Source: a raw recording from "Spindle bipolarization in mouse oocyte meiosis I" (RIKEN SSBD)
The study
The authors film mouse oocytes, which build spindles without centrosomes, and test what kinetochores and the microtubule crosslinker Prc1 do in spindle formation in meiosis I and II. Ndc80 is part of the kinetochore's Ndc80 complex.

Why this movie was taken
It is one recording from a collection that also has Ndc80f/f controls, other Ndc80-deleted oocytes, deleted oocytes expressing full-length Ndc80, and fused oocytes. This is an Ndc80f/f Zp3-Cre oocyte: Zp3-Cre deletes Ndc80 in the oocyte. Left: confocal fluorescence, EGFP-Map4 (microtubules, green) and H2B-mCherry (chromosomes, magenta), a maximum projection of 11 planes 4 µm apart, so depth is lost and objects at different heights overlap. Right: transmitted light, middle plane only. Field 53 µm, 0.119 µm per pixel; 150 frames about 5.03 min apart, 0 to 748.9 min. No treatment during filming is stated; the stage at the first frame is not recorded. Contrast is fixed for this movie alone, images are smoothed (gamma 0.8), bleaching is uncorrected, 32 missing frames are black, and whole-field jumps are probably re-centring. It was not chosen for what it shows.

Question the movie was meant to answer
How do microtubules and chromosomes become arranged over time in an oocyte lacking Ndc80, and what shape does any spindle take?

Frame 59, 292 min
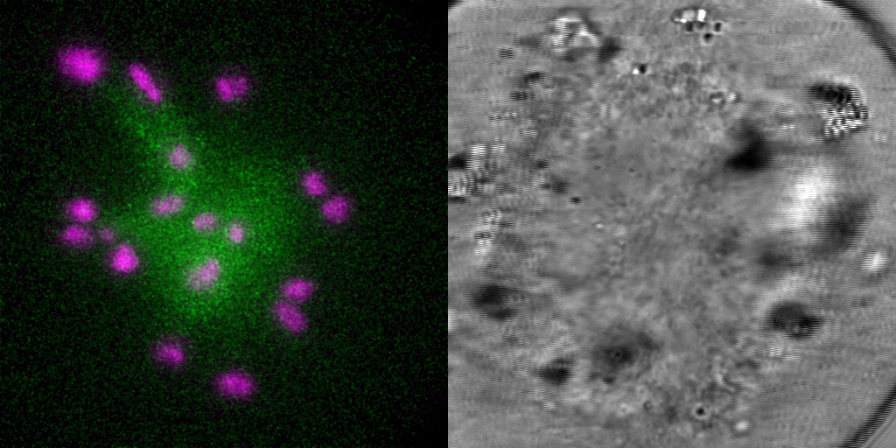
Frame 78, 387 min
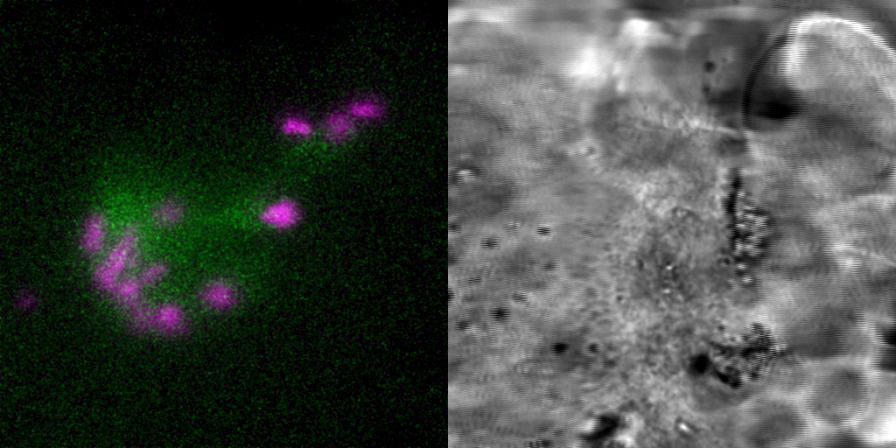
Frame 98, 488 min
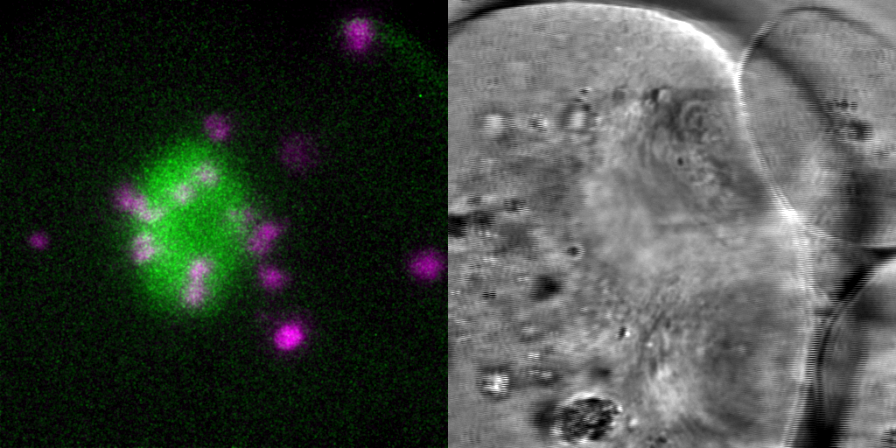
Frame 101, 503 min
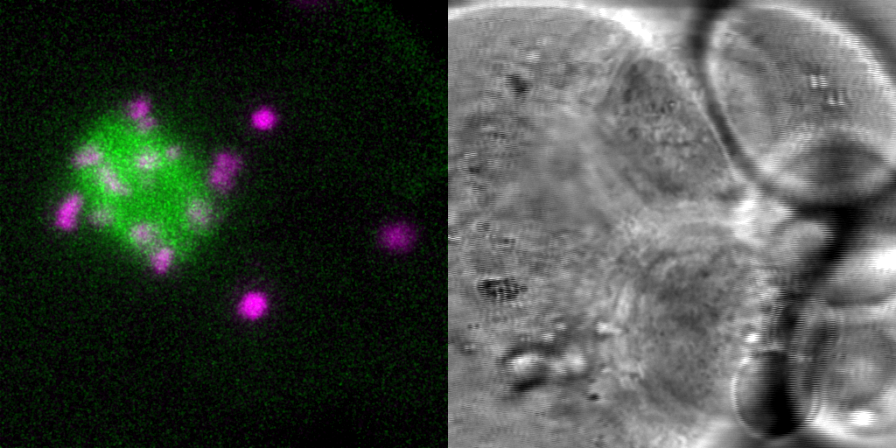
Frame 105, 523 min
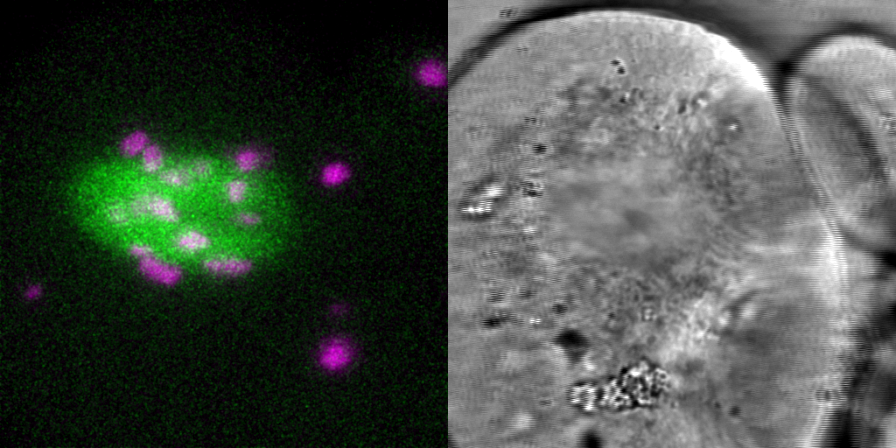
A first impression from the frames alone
Most chromosomes gather in an arc and then a clump as microtubules dwindle, although Ndc80 is absent. At 362 min the microtubules form a V with one shared corner and chromosomes spread along both arms. By 387 min many H2B-mCherry bodies lie in an arc on one side of the fading array, and by 402 min most of them form a compact clump. Chromosomes that scattered for five hours are thus collected in under an hour at probable anaphase onset. Without end-on pulling, this might reflect poleward transport by dynein, collapse of the array around one dominant pole, cytoplasmic or cortical flow, or adhesion between chromosome surfaces at mitotic exit. Chromosomes at the arm tips are left out, so distance may decide which are cast off.

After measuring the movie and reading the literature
Scattered chromosomes gather briefly as meiosis I ends
In two of two filmed mouse egg cells lacking the kinetochore protein Ndc80, chromosomes that had been scattered for hours drew together within about 35-50 minutes as the first division ended and then spread out again; the source paper already uses this inward movement to define the start of anaphase.

The force that gathers the chromosomes was not tested: the movie has no cell-cycle reporter, no kinetochore marker, no z-stack and no inhibitor. What can be checked is whether they gather, and they do.

An oocyte lacking Ndc80 cannot make normal end-on attachments, and its chromosomes drift around a shapeless microtubule mass for hours. Around 362-412 min most come together. The share of H2B signal within a 6-µm-radius disc, never above 0.29 in 45 earlier MI frames, rises from 0.22 to 0.75, while median separation falls from 22 to 8.5 µm. The images are maximum projections, which could fake closeness, but the scattered set never projected this tightly before and the event repeats. Microtubule signal dips to about two thirds of its MI level at 397 min and then climbs to 1.6 times that level, so bleaching is not the cause.

Gathering is seen in 2 of 2 deleted oocytes filmed through MI exit: in the second, separation falls from 27.5 to 6.2 µm between 359 and 394 min. In both, the clump loosens again within roughly 50-70 minutes as the MII spindle grows. In the single control, chromosomes split into two bunched sets. The rescue and the fused pair showed no anaphase in the frames viewed.

Several measurements limit the story. In this movie chromosome spread and microtubule amount leave their MI range at the same frame, 76, so neither leads. In the second oocyte the microtubule dip is small and absent from the summed signal. In both, cell shape begins to change within 5-10 minutes of the gathering, so cortical flow remains possible. The left-arm tip group appears to join the clump, so arm tips are not simply left out, though identities are inferred.

The simplest reading is anaphase I on a spindle without two poles: at M-phase exit the array contracts and brings chromosomes inward. Dynein, array contraction and loss of outward chromokinesin force are equally untested. Kinetochore-independent movement to one pole is known from DNA beads in mouse eggs, where it needs dynein. Surface adhesion of the Ki-67 kind could help the last compaction.

The source paper already covers the finding. Its Methods define anaphase I onset by 'centripetal movement of chromosomes and shrinkage of the microtubule mass', in agreement with securin, and its Results call this aberrant anaphase I. Left here are a time course and the re-scattering in two oocytes, so interest is low.

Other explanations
1. Projection or rotation: about 2%. 45 earlier frames never exceed a 6-µm share of 0.29, against 0.75, and it repeats in a second oocyte. No z-stack was available to measure 3D distances. 
2. Cortical or cytoplasmic flow, or squeezing: stronger than I first said. In the main movie the edge is still round at frame 73 and flat by 75; in other5 it is already angular at 73-74. Gathering and shape change thus start within about 5-10 min of each other, so order does not exclude it. Flow not measured. Sole cause about 15%; contributor about 40%. 
3. Chromosome surface adhesion (Ki-67 type): fits the last compaction (frames 78-83) and re-dispersal at MII entry; poorly explains bodies many µm apart approaching. Sole cause about 10%; late contributor about 50%; untested. 
4. Dynein transport along arms (one form of the best explanation): precedent on DNA beads in mouse eggs; untested; about 35% as the dominant first-phase force. 
5. Bleaching, focus or missing frames: rejected as the cause; green recovers above its former level.

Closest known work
Nearest: PMC7253481 (opened), same dataset and genotype; it reports centripetal chromosome movement with microtubule shrinkage at anaphase I. Left as new: only a measured time course and the later re-scattering in two oocytes. 
PMC2664963 (opened): DNA beads and sperm chromatin in mouse eggs move poleward at anaphase II without kinetochores, all to one pole; dynein inhibition blocks the beads. Same: kinetochore-independent, one-sided gathering at anaphase. Differs: MII, artificial chromatin, bipolar spindle. 
PMC8786303 (opened; review): Ki-67 switches from keeping chromosomes apart to clustering them at mitotic exit. Differs: somatic mitosis; no oocyte test in the passages read. 
PMC4481507 (abstract only): kinetochore-independent segregation by lateral bundles in C. elegans oocytes. 
PMC9302971 (abstract only): KIF22 must be inactivated in anaphase, a lead for loss of outward force.

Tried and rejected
Withdrawn after a further test: that chromosomes gather before microtubules decline. Withdrawn after checks: that cell-shape change clearly follows gathering. Counting bodies to ask whether bivalents split: unreliable because of overlap. Per-chromosome tracks across 5-min gaps: too ambiguous for speeds. The 6-µm share in other5 is biased by a bright clump at an arm tip (frame 74), so pair distance was used. Whole-field radius of gyration is inflated by outliers. Projection and bleaching were tested and rejected. Distance as the rule for who is left out: not supported. Green sums are affected by field clipping at frames 70-75 and by gamma; undoing the nominal gamma gave the same first frame (76) in the main movie and frame 80 in other5.

